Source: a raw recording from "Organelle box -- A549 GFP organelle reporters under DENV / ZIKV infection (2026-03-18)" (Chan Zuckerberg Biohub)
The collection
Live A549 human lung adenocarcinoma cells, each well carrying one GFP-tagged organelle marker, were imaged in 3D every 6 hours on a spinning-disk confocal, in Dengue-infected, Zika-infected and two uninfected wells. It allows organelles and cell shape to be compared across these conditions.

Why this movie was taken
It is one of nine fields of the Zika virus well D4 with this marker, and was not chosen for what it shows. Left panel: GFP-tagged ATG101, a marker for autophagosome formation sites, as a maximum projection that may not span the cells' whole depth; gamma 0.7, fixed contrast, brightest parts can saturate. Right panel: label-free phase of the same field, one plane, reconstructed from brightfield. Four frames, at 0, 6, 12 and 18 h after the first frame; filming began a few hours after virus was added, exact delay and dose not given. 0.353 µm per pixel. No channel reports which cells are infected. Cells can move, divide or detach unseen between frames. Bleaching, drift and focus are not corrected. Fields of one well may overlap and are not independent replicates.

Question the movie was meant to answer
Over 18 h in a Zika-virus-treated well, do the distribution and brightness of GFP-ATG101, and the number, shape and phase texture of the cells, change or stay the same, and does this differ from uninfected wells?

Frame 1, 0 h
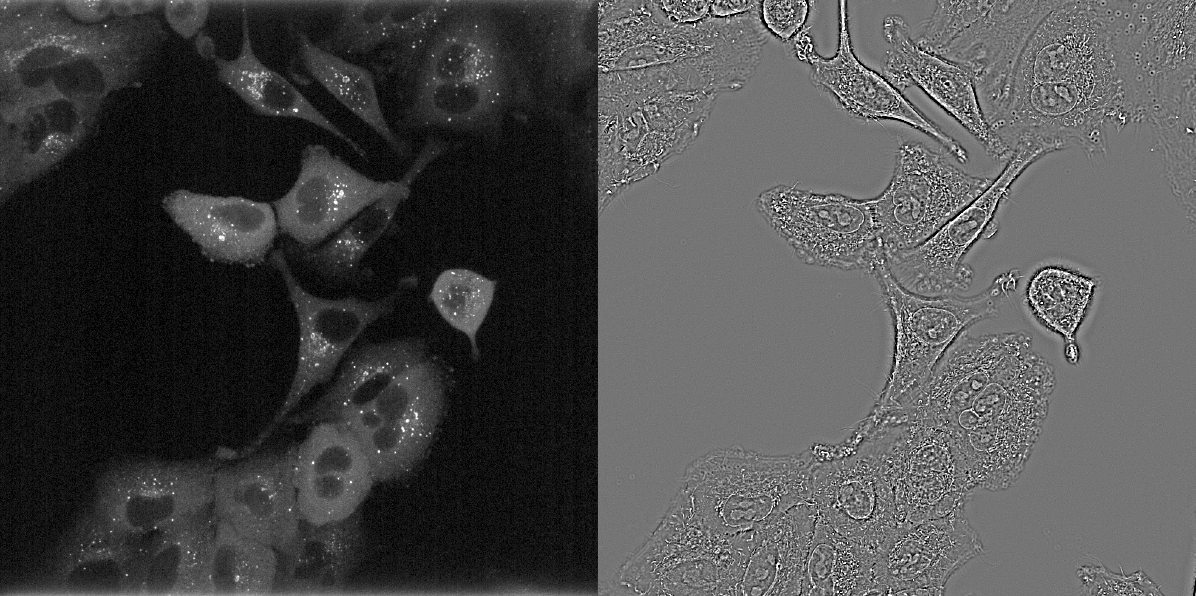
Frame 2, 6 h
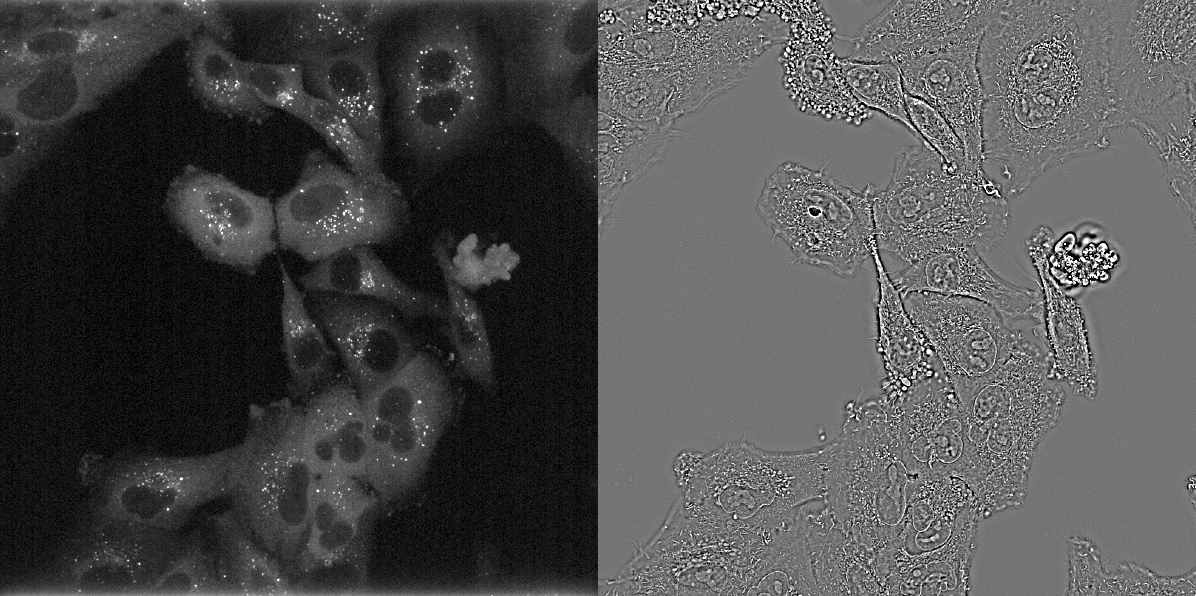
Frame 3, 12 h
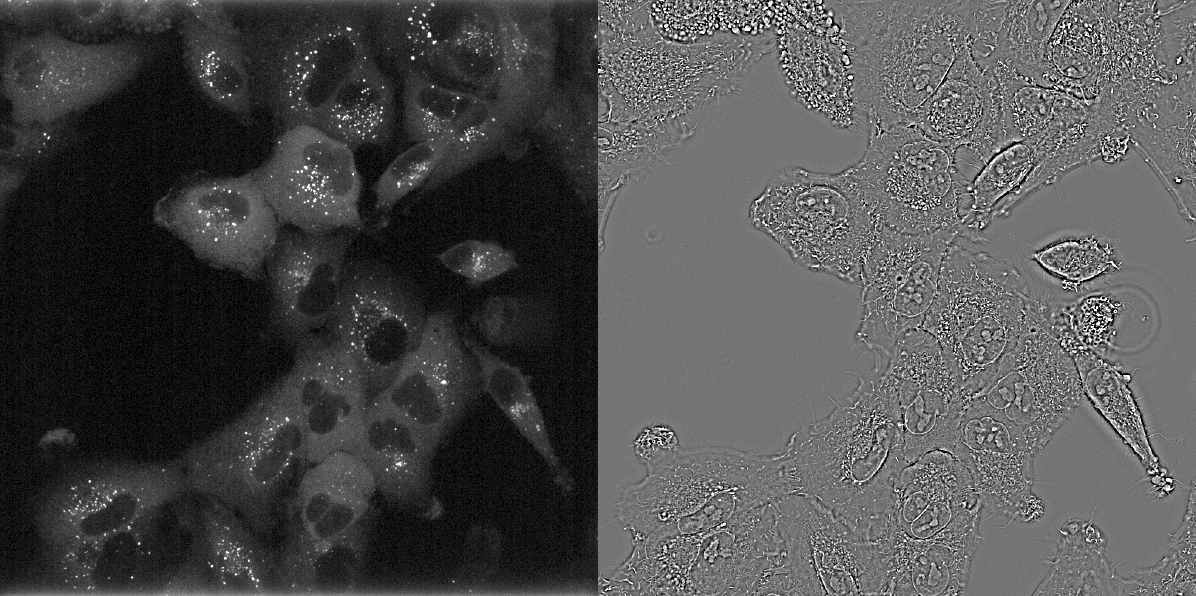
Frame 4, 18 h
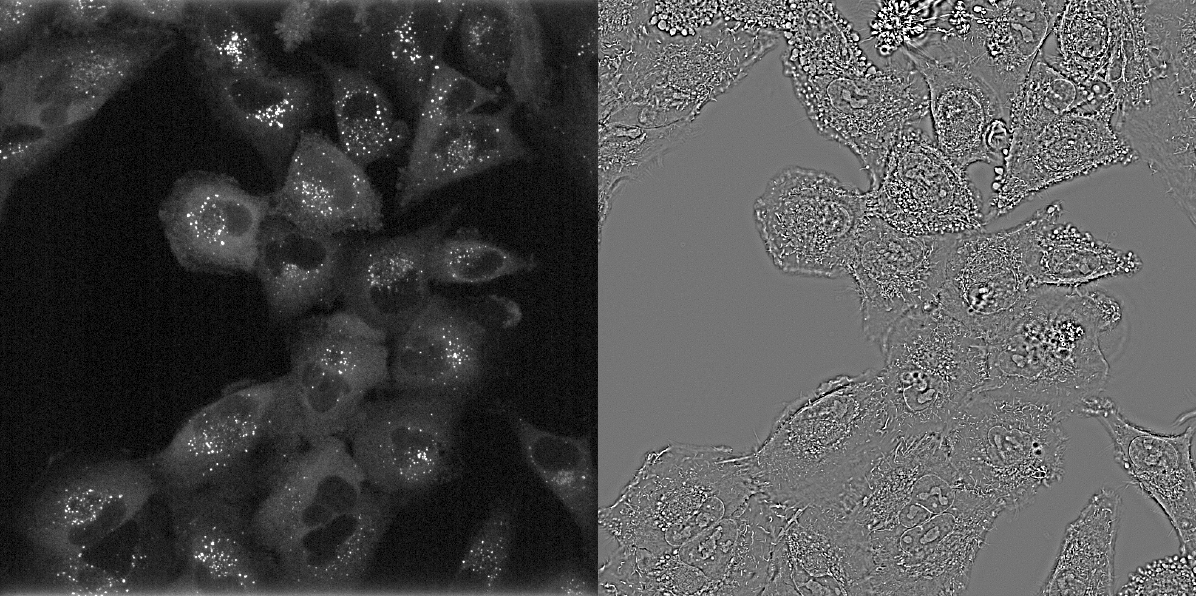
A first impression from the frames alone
ATG101 puncta go from a juxtanuclear cluster to a ring around a rounded cytoplasmic zone. Frames: this cell stays in place for 18 h. Its puncta form a compact cluster beside the nucleus at 0 and 6 h, lie in the hollow of a curved nucleus at 12 h, and surround a granular zone about 8 µm across at 18 h, with few puncta inside it. Known: Zika replication membranes gather on one side of the nucleus at the microtubule-organizing centre, and a normal Golgi-centrosome region can also be ringed by autophagic or lysosomal vesicles. Inference: a growing membrane compartment may push the nucleus and vesicles outward, with initiation sites or later autophagic vesicles at its border. A flattened view of a normal Golgi region is the main alternative.

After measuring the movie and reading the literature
Autophagy-start dots ring a zone beside the nucleus
In one cell of a Zika-treated well, dots of an autophagy-starting protein went from a cluster beside the nucleus to a ring around a zone about 7 µm across; clear rings were seen in only 2 of 80 dot clusters at that time, and nothing shows whether the ring surrounds a virus factory, a normal Golgi region or a hidden part of the nucleus.

No viral stain, Golgi or ER marker, or z-stack was available, so infection and the identity of the ringed zone are untested. The comparison that could be made, ring frequency against uninfected wells, gives no secure difference.

One A549 cell in this Zika-treated well can be followed in place for 18 h. Its ATG101 puncta sit as a loose cluster on one side of the nucleus at 0 and 6 h, spread around a hollow zone at 12 h, and form a near-complete ring at 18 h: 19 puncta in the annulus, none above threshold in the inner 9 px, largest gap 45 degrees. The puncta-poor core is about 6.4-7.6 µm across. Diffuse GFP there is intermediate: 18-19, against 25 in the surrounding band and 12-13 in the nucleus. Random placement gives as hollow a pattern in 4-8% of trials. The second cell named looks ringed, but no more than chance (p = 0.41).

The nucleus is concave at 6 and 12 h. At 18 h its visible outline is no longer concave and is about 30% smaller. The lost area about equals the core. Either the zone overlaps the nucleus, or part of the core is a covered nuclear lobe; a maximum projection could turn either into this ring. A brighter band between core and nucleus and the lack of an envelope in phase argue against the lobe.

Clear rings occur in 2 of 80 clusters at 18 h, both in this movie. Clear or partial ones occur in 4/21 clusters here, 2/23 in other Zika fields, 4/11 in Dengue and 1/25 uninfected. The computed test gives 8/64 Zika against 0/29 uninfected late, but 6/40 against 3/21 early, and without a size cut 8/50 here against 6/50 uninfected over all times. Puncta also become more numerous here (356 to 617), which makes rings easier to see.

The precedent is strong. Zika forms a rounded or toroidal compartment beside a bean-shaped nucleus, with Golgi on its surface and/or core (PMC8699624), and gathers replication vesicles on one side of the nucleus in A549 (PMC13288479). A discrete toroid may depend on strain (PMC13517270). None of the passages I read places ATG101 around it; that arrangement, in one clear cell, is all that is left as new.

My commitment: a real ring in one projected cell, probably around the Golgi-centrosome zone, with about 35% odds that a viral compartment fills it. The dataset record reports nothing on this.

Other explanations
1. Ordinary Golgi/centrosome region ringed by autophagic puncta: about 30%. For: puncta are juxtanuclear in uninfected cells too; main-movie spots rise 356 to 617, so rings are easier to see; 3 of 21 uninfected clusters pass the computed test at 0-6 h. Against: no clear ring in 54 uninfected clusters scored at 12 and 18 h.
2. Core is partly a nuclear lobe under or over cytoplasm, puncta lining it in projection: about 20%. For: visible nucleus loses about 34 µm², matching the core, and core GFP is midway between nucleus and cytoplasm; puncta line a nucleus elsewhere (18 h, y 107 x 363). Against: a brighter band (20-22) separates core from nucleus and no envelope surrounds the core in phase.
3. Chance pattern among about 25 puncta, picked from many cells: about 15%. For: p 0.04-0.08 before correction for 80 clusters viewed. Against: nearly even ring, GFP-poor core, and a hollow pattern also at 12 h.
An aggresome with a vimentin cage is counted under the viral reading, since that paper describes the two as the same structure.

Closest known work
NEAREST OPENED: PMC8699624 (passages read). Zika builds a toroidal compartment beside the nucleus in SNB19 astrocytoma cells; nucleus typically bean-shaped; Golgi on surface and/or core; mature compartments in 79% of infected cells at 24 h. Same: position, nuclear distortion, time scale, an organelle at the border. Differs: infected cells identified by stain, another line, no ATG101 in the passages read. Left as new: only the ATG101 arrangement, in one clear cell of unknown infection.
PMC13517270 (passages read): NS3 builds a similar compartment; of three viruses only strain MR766 consistently made a discrete toroid, not PRVABC59. Strain here unknown.
PMC13288479 (passages read): asymmetric replication vesicles at the centrosome in Zika-infected A549, with ubiquitinated proteins and a vimentin cage. Same cell line and virus. Searching it for LC3, p62 or lysosome text returned nothing.
PMC10754076 (passages read): live imaging of ER gathering into main perinuclear compartments in flavivirus infection; no autophagy or lysosome passage found.
PMC9596533 (passages read): LC3 probe followed in astrocytes infected with other flaviviruses; no ring in the passages read.
PMC9033585 (abstract only): aggresomes grow from a ring of phosphorylated HSP27 at the centrosome; not viral.

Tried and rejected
First hollowness test with a strictly empty core gave p = 0.08 for the visible ring, so it missed the positive case and was not used alone; its hits of 8 px or more were 4 in the main movie, 1 in Dengue and 0 in the uninfected and other Zika fields. A relaxed test allowing one spot found the ring at p = 0.04, but was tuned after seeing the miss. Many of its other hits are not rings by eye, and it disagrees with hand scoring for Dengue (0/9 computed late, 4/11 partial by hand at 18 h). A looser ring search mostly returned nuclei and solid clusters. Fisher tests on 12+18 h counts: 8/64 Zika against 0/29 uninfected, p = 0.054; without the main movie 4/31 against 0/29, p = 0.11; at 0+6 h 6/40 against 3/21, p = 1.0. They treat repeated cells and fields as independent, so they are not relied on. Steady pushing of the nucleus was rejected: the visible concavity is there at 6 and 12 h and absent at 18 h. The eleventh search was refused.

